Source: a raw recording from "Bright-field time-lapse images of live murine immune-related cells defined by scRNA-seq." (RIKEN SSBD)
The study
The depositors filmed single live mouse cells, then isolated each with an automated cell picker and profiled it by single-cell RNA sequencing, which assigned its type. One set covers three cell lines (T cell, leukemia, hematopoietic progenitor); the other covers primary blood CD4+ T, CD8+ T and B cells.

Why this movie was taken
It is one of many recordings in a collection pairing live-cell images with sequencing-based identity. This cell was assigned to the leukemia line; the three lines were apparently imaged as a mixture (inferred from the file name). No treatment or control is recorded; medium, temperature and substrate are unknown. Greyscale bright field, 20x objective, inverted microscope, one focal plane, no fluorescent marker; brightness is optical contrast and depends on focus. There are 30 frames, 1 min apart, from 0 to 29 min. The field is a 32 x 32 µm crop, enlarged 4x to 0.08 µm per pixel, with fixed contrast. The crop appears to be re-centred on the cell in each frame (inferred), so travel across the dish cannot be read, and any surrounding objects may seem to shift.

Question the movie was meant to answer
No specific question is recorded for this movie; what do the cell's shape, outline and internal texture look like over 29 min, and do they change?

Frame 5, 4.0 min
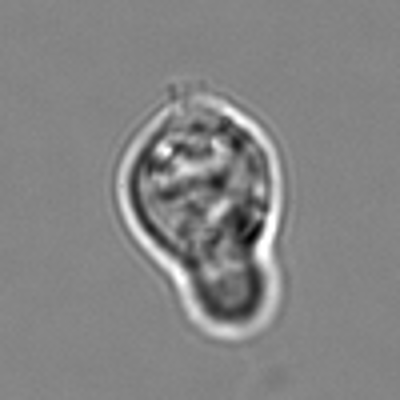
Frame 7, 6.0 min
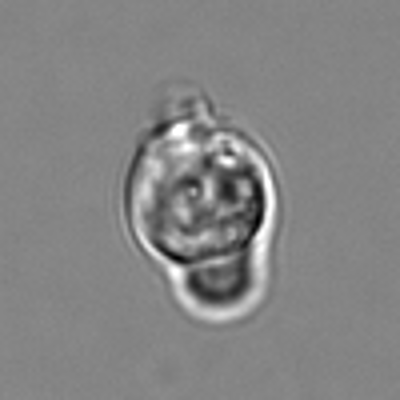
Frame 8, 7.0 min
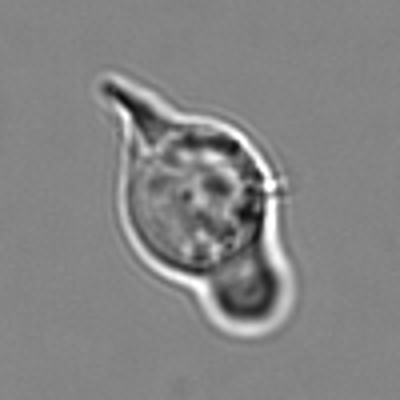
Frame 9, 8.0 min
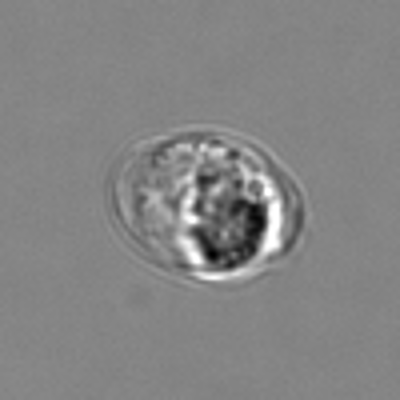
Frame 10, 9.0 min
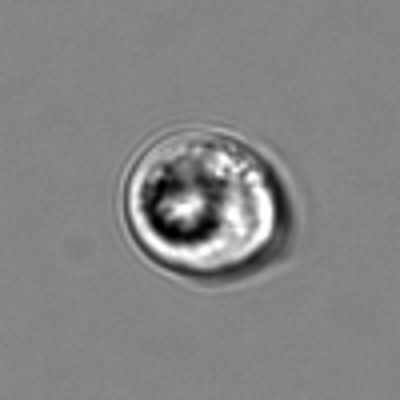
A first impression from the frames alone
Possible shape rhythm of about 5 min: compact, nearly protrusion-free states recur. Seen: at 14, 18 and 23 min the body is rounded, the lobe is distinct and the front lacks a clear sheet or spike; at 28 min the same shape returns with only a small refractile point at the front. Between these times the cell usually carries veils, spikes or an elongated end (16-17, 19-22, 24-27 min). Earlier compact states at 3 min and 8-9 min would extend the series with similar spacing, although 11 min is also smooth and does not fit neatly, and the neck is also narrow at 20-21 min. Inference: protrusion and cortical contraction may alternate as a relaxation oscillator, with membrane tension, RhoA-type contractility or calcium setting the period. The notes describe repeated pinches but no period. There are only about four to six events, chosen by eye, so chance is a serious alternative.

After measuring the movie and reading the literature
Leukemia cell's apparent five-minute shape rhythm is unproven
One crawling mouse leukemia cell tucked in its protrusions nine times in 29 minutes, about every three minutes as random fluctuation would give; four late tuck-ins fall 4-5 minutes apart, too few to show a rhythm.

The tests that could establish an oscillator, faster sampling, reporters and ROCK inhibition, cannot be run here. Neck width could be measured in only 3 of 30 frames. What follows concerns the outline of one cell.

The cell is a polarised, crawling-type leukemia cell: a round body, a dark lobe at one end, short-lived veils and spikes mostly at the other. The compact states exist. At 18, 23 and 28 min the longest diameter is 19.2-20.4 um, against 21-25 um in the extended frames between them. The fourth, 14 min, is weaker.

Over the whole movie they do not form a five-minute series. A combined extension score reaches nine minima, at 3, 6, 9, 11, 14, 18, 21, 23 and 28 min, on average 3.1 min apart. Random numbers give 9.3 minima, 3.0 min apart. The proposed series needs 6, 11 and 21 min to be passed over. Lag-5 autocorrelation is at most 0.17 and shape measures disagree on period.

The late half is the best case for a rhythm, and it counts against my reading. Taking 13-29 min and a five-minute lag as given, mean autocorrelation over four features is 0.35 (p=0.0045), and area passes the step-shuffle test (p=0.001). But the window was chosen because it looked rhythmic, and the features are correlated. Searching over start and lag gives p=0.16-0.35 by shuffling. A wave fitted there does not predict the first eight frames (r between -0.25 and 0.13), and the score changes from 0.36 to -0.04 with segmentation setting. Three intervals cannot decide it.

The 8-11 min episode is different. Bright rim pixels fall from about half to 4-13%, and at 9-10 min the lobe overlies the body. Projection of a tilted or lifted cell probably produced that compactness; this is inferred from one focal plane.

None of five other movies shows the peak in the combined score, but only one cell is comparably motile, so absence there is 0 of 1.

The negative is limited: with rhythm equal to noise, 30 frames would detect it 59% of the time, and a 50 or 75 s cycle would look like five minutes. The nearest demonstrated relative is the T-cell cycle of about 100 s (PMC9090490); Dictyostelium oscillates at 2.5-3.5 min (PMC2581918). RhoA bursts in other cells (PMC7380942) make an oscillator plausible in general, but RhoA, tension and calcium are unmeasured here. The record mentions no rhythm. I conclude: ordinary irregular protrusion and retraction, with a late five-minute spacing that is unproven.

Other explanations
(1) A genuine noisy protrude-retract cycle of 4-5 min starting after the cell reorients at about 12 min. About 15%. For: late-window tests above. Against: 4 events and 3 intervals (4, 5, 5), window chosen afterwards, searched p 0.16-0.35, threshold dependence, 0 of 1 motile sister cells. Features are correlated, so their agreement is not independent confirmation.
(2) Aliasing of a faster cycle. About 6%. Arithmetic: 50 s or 75 s sampled every 60 s would appear as 5 min. For: minute-scale Rho bursts in other cells (PMC7380942). Against: the published T-cell cycle of about 100 s (PMC9090490) would alias to 2.5 min, and no stable peak spans the movie. Not testable at 1-min sampling.
(3) Tilt or focus as the cause of apparent rounding: about 90% for 8-11 min; poor for 18, 23 and 28 min, where rim fraction is normal at 0.62, 0.58, 0.60.
(4) RhoA-, tension- or calcium-timed relaxation oscillator as stated: about 2-3%, a subset of (1); untested.

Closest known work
Nearest, PMC9090490 (passages read): cytotoxic T cells in 3D collagen, lattice light-sheet; in run mode shape oscillates about every 100 s (front widening with uropod retraction, then forward extension). Same: front and rear lobe, alternating compact and extended shapes. Differs: cell type, 3D matrix, fast sampling, period one third as long, periodicity demonstrated. Left as new if rival 1 were true: only a slower period in a leukemia cell; nothing new is established here.
PMC2581918 (passages read): Dictyostelium shape shows elongation, rotation or oscillation, with rotation and oscillation periods of 2.5-3.5 min, tested by autocorrelation. Differs: organism, shorter period.
PMC7380942 (passages read): RhoA/Rac1 oscillations; RhoA bursts about once a minute at the front, one or two per 10 min at the rear. Mechanism of the proposed kind; other cells, with RhoA activity measured.
PMC11378911 (abstract only): excitable Rho dynamics during endothelial protrusion and retraction.
PMC2864235 (abstract only): amoeboid motility as alternating expansion and retraction, the ordinary behaviour seen here.

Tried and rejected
Duplicate or spliced frames: none, every step differs by 8.8-13.2 grey levels with background 132. Nulls: frame shuffle, step shuffle (the test the reader proposed), AR(1), search over start frame and lag, white-noise minimum spacing, out-of-sample phase. Positive control: synthetic 5-min sinusoids. Four segmentation settings: the minima at 18 and 23 min mostly persist, the periodicity does not. Neck width: attempted and failed, measurable in only 3 of 30 frames, so the neck part of the finding is untested. Not runnable: blind human scoring, faster sampling, RhoA or calcium reporters, ROCK inhibition. Projection: a single 2D focal plane can and probably did produce the 8-11 min compact states; no averaging or dropped frames are recorded, but cropping and 1-min sampling could hide travel and alias fast cycles.

